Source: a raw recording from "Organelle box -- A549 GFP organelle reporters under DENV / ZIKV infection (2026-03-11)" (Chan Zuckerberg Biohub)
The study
Live human A549 lung adenocarcinoma cells, each well carrying one GFP-tagged organelle marker, were imaged in 3D every 6 h on a spinning-disk confocal. There were four conditions: two uninfected wells, one dengue-infected and one Zika-infected. For this marker the archive holds 35 fields (17 uninfected, 9 dengue, 9 Zika).

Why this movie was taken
It is one uninfected control field (well B6) in a systematic collection, not chosen for any event. Left panel: GFP-tagged GOLGA2, a Golgi apparatus marker, as a maximum projection that may not span the whole cell depth, shown with gamma 0.7; the brightest parts can saturate. Right panel: label-free phase of the same field, one plane, reconstructed from brightfield. No virus was added to this well, and no channel reports infection. Machine-predicted nucleus and membrane channels are not shown. There are only 4 frames, at 0, 6, 12 and 18 h after the first, at 0.353 µm per pixel; cells can move, divide or detach unseen between frames. Bleaching, drift and focus are uncorrected. Fields of one well may overlap and are not independent replicates.

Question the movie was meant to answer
Without virus, how do the Golgi marker's distribution and brightness, and the cells' shape, number and position, compare across 18 h, as a reference for the infected wells?

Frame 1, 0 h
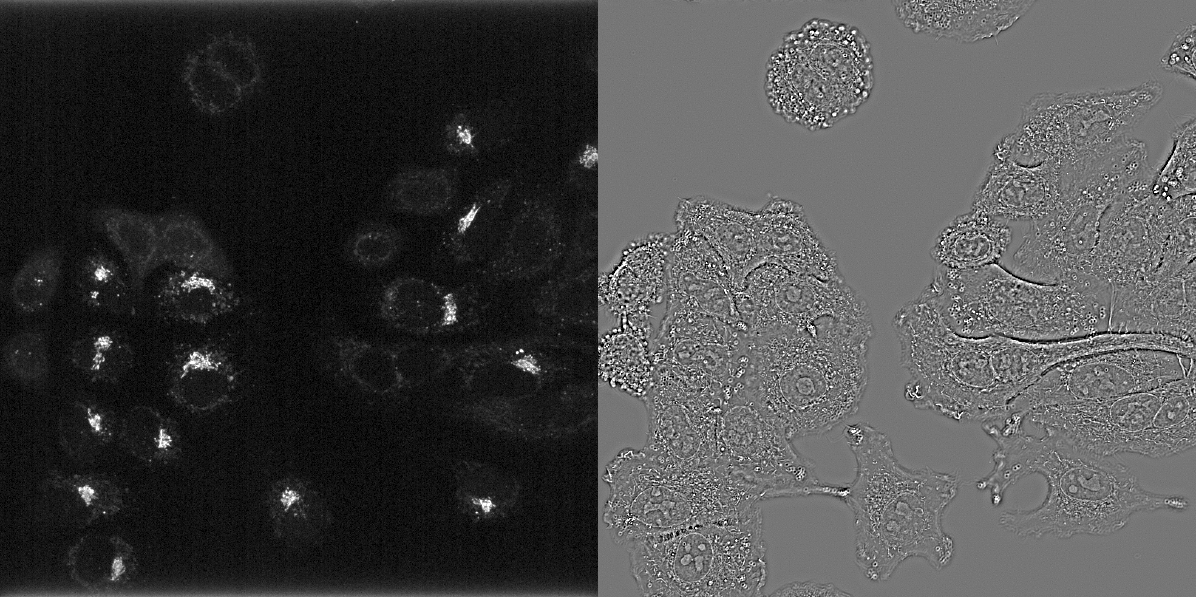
These A549 cells, a lung adenocarcinoma line, hold an assembled, interphase-like Golgi, gathered beside the nucleus in most of the cells that label strongly. GOLGA2 (GM130) is a cis-Golgi matrix protein. Work in other cells shows that it acts in the tethering of incoming membrane, holds GRASP65 at the cis-Golgi and recruits AKAP450 to nucleate the Golgi microtubules that cluster stacks into a ribbon, which dynein keeps near the centrosome (PMC8834581). Mammalian cells normally break this ribbon down for mitosis and rebuild it afterwards.

Here the ribbon forms a compact cluster or a cap along one side of the nucleus. In the two large cells at the edge of the left island it arches over the nucleus, with small puncta around it that are probably peripheral cis-Golgi elements or transport intermediates. Several cells show no clear ribbon. The isolated round, granular cell has only a faint mesh outlining two nucleus-sized ovals, so it may be binucleate or lobed. Two rounded, granular neighbours at the outer side of the left island carry haze and a few scattered puncta; they could be freshly divided daughters. Low tag expression, a dispersed Golgi or a Golgi outside the projected depth could explain the dim cells.

Phase shows two spread epithelial islands separated by bare substrate, with a looser cell joined to the left island by a thin process and another lone cell below the right island. With no virus added, the series asks how much Golgi shape, marker brightness and cell arrangement vary on their own, a baseline for judging the dengue and Zika wells.

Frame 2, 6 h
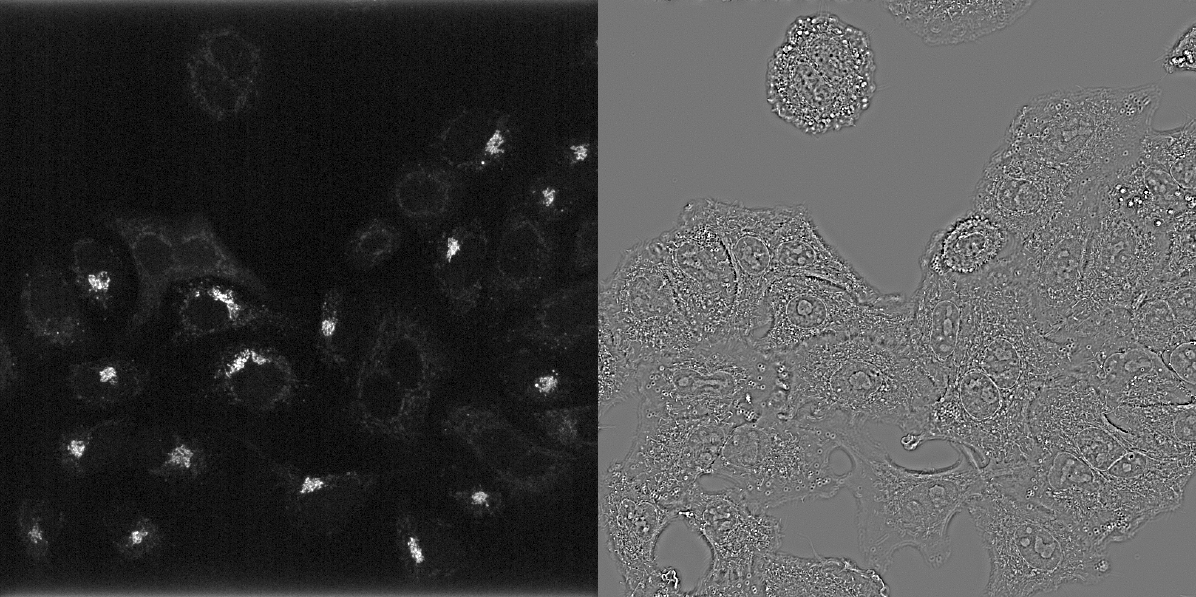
The two islands have joined into one sheet: cells spread and crawled over the bare substrate between them and now touch through the middle of the field, leaving only smaller gaps lower down. Cell cover rises from about 63% to 71% of the field. Rac- and Arp2/3-driven lamellipodia probably power this, with cadherin contacts holding cells where they meet, although divisions between frames could also have added cells. The formerly looser cell is now thinly spread and drawn into the sheet, and flat cells occupy the place of the two rounded cells at the outer side of the left island.

The Golgi stays assembled but begins to reorient. In the upper of the two large cells the ribbon has swung roughly 50° around the nucleus, toward the side where the islands met; in the lower one it still arches over a nucleus that has itself moved about 20 µm toward the former gap. In other migrating cells, Cdc42 signalling and dynein turn the centrosome and Golgi toward the leading edge (PMC8834581), which could explain the swing in the upper cell but not the lower cell's unturned ribbon; the nucleus may simply have rotated. Most other labelled cells hold one compact juxtanuclear cluster.

The faint pair at the top of the left island and the isolated granular cell still lack a clear ribbon. Six hours is much longer than a typical mitosis, so weak or absent tag expression now seems likelier than mitotic Golgi breakdown.

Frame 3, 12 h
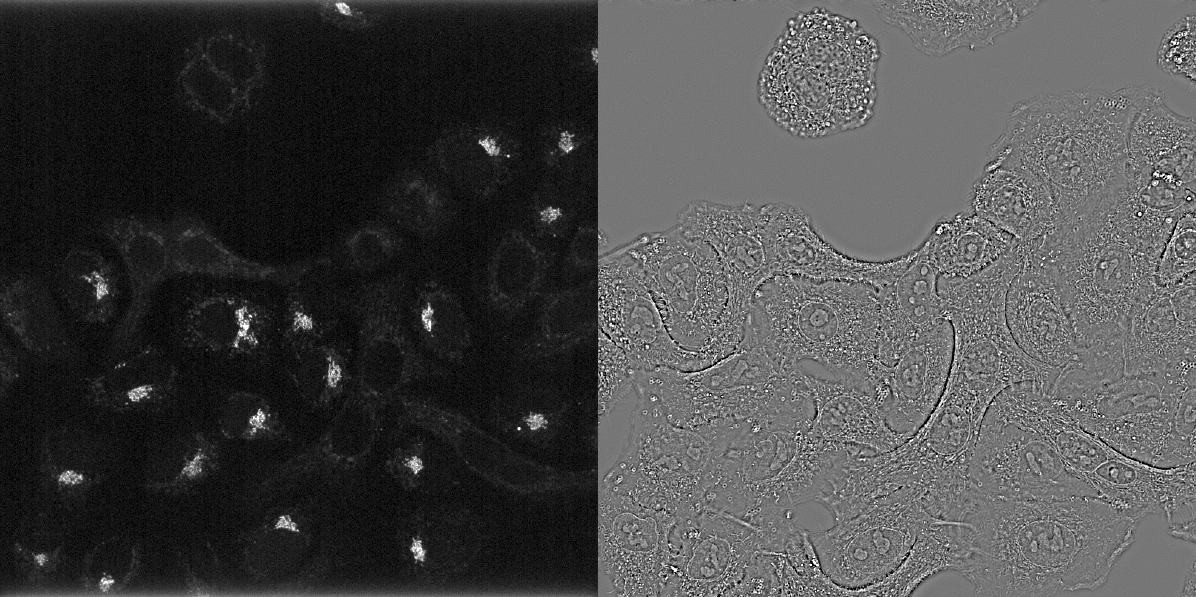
The epithelial sheet is filling its remaining holes: phase shows the lower gaps mostly covered, with one small enclosed opening left. The largest, about 550 µm² at 6 h, has shrunk to about 80 µm². Cells probably closed them by spreading and crawling, though unseen divisions could have helped. Along the upper free margin, one cell of the weakly labelled pair has stretched into a smooth concave edge reaching the next cells. In other epithelia, concave edges favour contractile actomyosin cables over lamellipodia (PMC12527913), so this one is probably under tension.

The Golgi repositions without dispersing. In the upper large cell, the GOLGA2-labelled ribbon has swung roughly another 50° the same way and is now a thick block at the side of the nucleus facing the cells where the islands joined. A continued turn is more than a momentary wobble; the centrosome and microtubules may be reorienting, or the nucleus turning. The lower large cell's neighbourhood has rearranged too much to match it confidently; nearby labelled cells hold compact juxtanuclear clusters.

The isolated granular cell still shows only a faint perinuclear mesh, yet its footprint has grown from about 1,490 to 1,730 µm² since 6 h, so it is attached and spreading. The weakly labelled pair stays dim. Persistence through 12 h further favours low tag expression over a mitotic Golgi, with autofluorescence a possible contributor.

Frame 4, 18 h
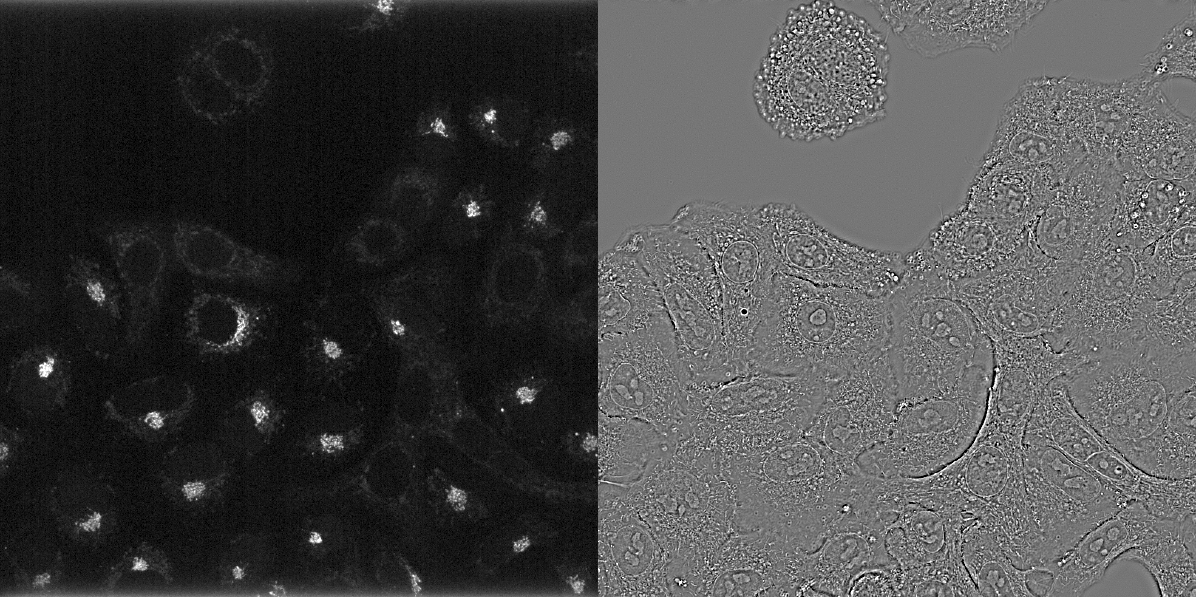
The sheet is becoming more crowded while the Golgi stays assembled. The small lower opening has closed, although bare patches remain near the sheet's edges. In the upper right lobe, about five cells now carry bright GOLGA2 clusters where three did before. At its outer corner, one large nucleus of about 17 by 21 µm with one Golgi has given way to two smaller nuclei, roughly 12 to 15 µm across, each with its own compact cluster. Division with Golgi inheritance is the likeliest reading there, though no mitosis was captured; the other added cell could have crawled in or brightened. The weakly labelled cell at the concave margin has become shorter and broader and its edge flatter, as if the tension I proposed has eased or cells have filled in beneath it.

The upper large cell's Golgi has stopped swinging and spread from a thick block into a thin crescent, reaching about 140° around the nucleus instead of about 85°, with a fainter mesh around the rest. Its ribbon is probably being remodelled along perinuclear microtubules. In RPE1 cells the Golgi extends along the nuclear envelope in S phase and largely encircles the nucleus in G2 (PMC7290758), so this cell may be approaching division; no cell-cycle marker tests that. Most neighbours keep tight clusters.

The isolated granular cell remains dim, its mesh still outlining two dark ovals, and has spread further.

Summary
GOLGA2 (GM130) marks the cis-Golgi, where it is known from other work to take part in membrane tethering and, through GRASP65 and AKAP450, in ribbon organisation (PMC8834581). Microtubules and dynein normally keep that ribbon near the centrosome. Most brightly labelled A549 cells here held a compact juxtanuclear Golgi at every time point while the population moved around them.

At 0 h two islands faced each other across bare substrate. By 6 h they had joined, by 12 h most lower holes were covered, and by 18 h the sheet was denser, though some margins stayed bare. Cell cover rose from about 63% to 71, 76 and 80%. Spreading and crawling probably drove the closure. At one corner of the sheet, a large nucleus at 12 h was replaced by two smaller ones at 18 h, each with a compact Golgi, so at least one division is likely.

In the upper large cell, the ribbon arched over the nucleus at 0 h, swung roughly 100° around it by 12 h toward the joined cells, and thinned into a crescent with a fainter mesh at 18 h. Weakly labelled cells persisted throughout.

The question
Partly answered. All four frames show juxtanuclear Golgi clusters in most brightly labelled cells, with no population-wide dispersal. Bright clusters away from the field's border number 15, 17, 17 and 22; including border cells, about 25 or more are visible at 18 h. One gain looks like division; migration or changed marker brightness could supply others. Cells go from two islands (0 h) to a joined sheet (6 h) that becomes more crowded (12 and 18 h). Summed cluster signal ends near its starting value, but the median cluster carries roughly a quarter less by 18 h. Division sharing one Golgi between daughters, bleaching, focus or a changed mix of cells could each do this, and saturation, gamma and projection depth prevent a firm brightness comparison. Two other uninfected fields show no clear steady fall in cluster brightness, and also contain crescent-shaped Golgi and, in one, a rounded pair with scattered puncta that looks newly divided. Isolated crescents or scattered puncta are therefore not by themselves signs of infection. One field is a useful reference for normal variation; a fair comparison needs all uninfected fields and the infected wells.

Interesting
First, the upper large cell's Golgi swings around the nucleus and then thins, while neighbours stay compact. It could be centrosome reorientation during migration, nuclear rotation, or the Golgi extension along the nucleus that RPE1 cells show in S and G2 (PMC7290758). I am confident of the movement, not its cause. Imaging every few minutes with centrosome, microtubule and cell-cycle markers would test it.

Second, the isolated granular cell keeps a faint mesh around two dark ovals from 0 h onward and enlarges its footprint from about 1,330 to 1,730 µm² by 12 h, spreading further by 18 h, when the field's edge cuts it. It could be binucleate, have a lobed nucleus, or be two tightly apposed cells. Its persistence is clear, its identity uncertain; DNA and membrane staining, with a viability dye, would distinguish these.

Third, one of the weakly labelled pair forms the upper margin's arc, which is concave at 12 h and straighter by 18 h. Actomyosin tension may shape this edge, but relaxation and cell infilling fit equally well, so my confidence is low. Live actin and myosin imaging plus laser cuts would test tension; anti-GM130 staining would show whether dim cells have a normal Golgi with little tag.

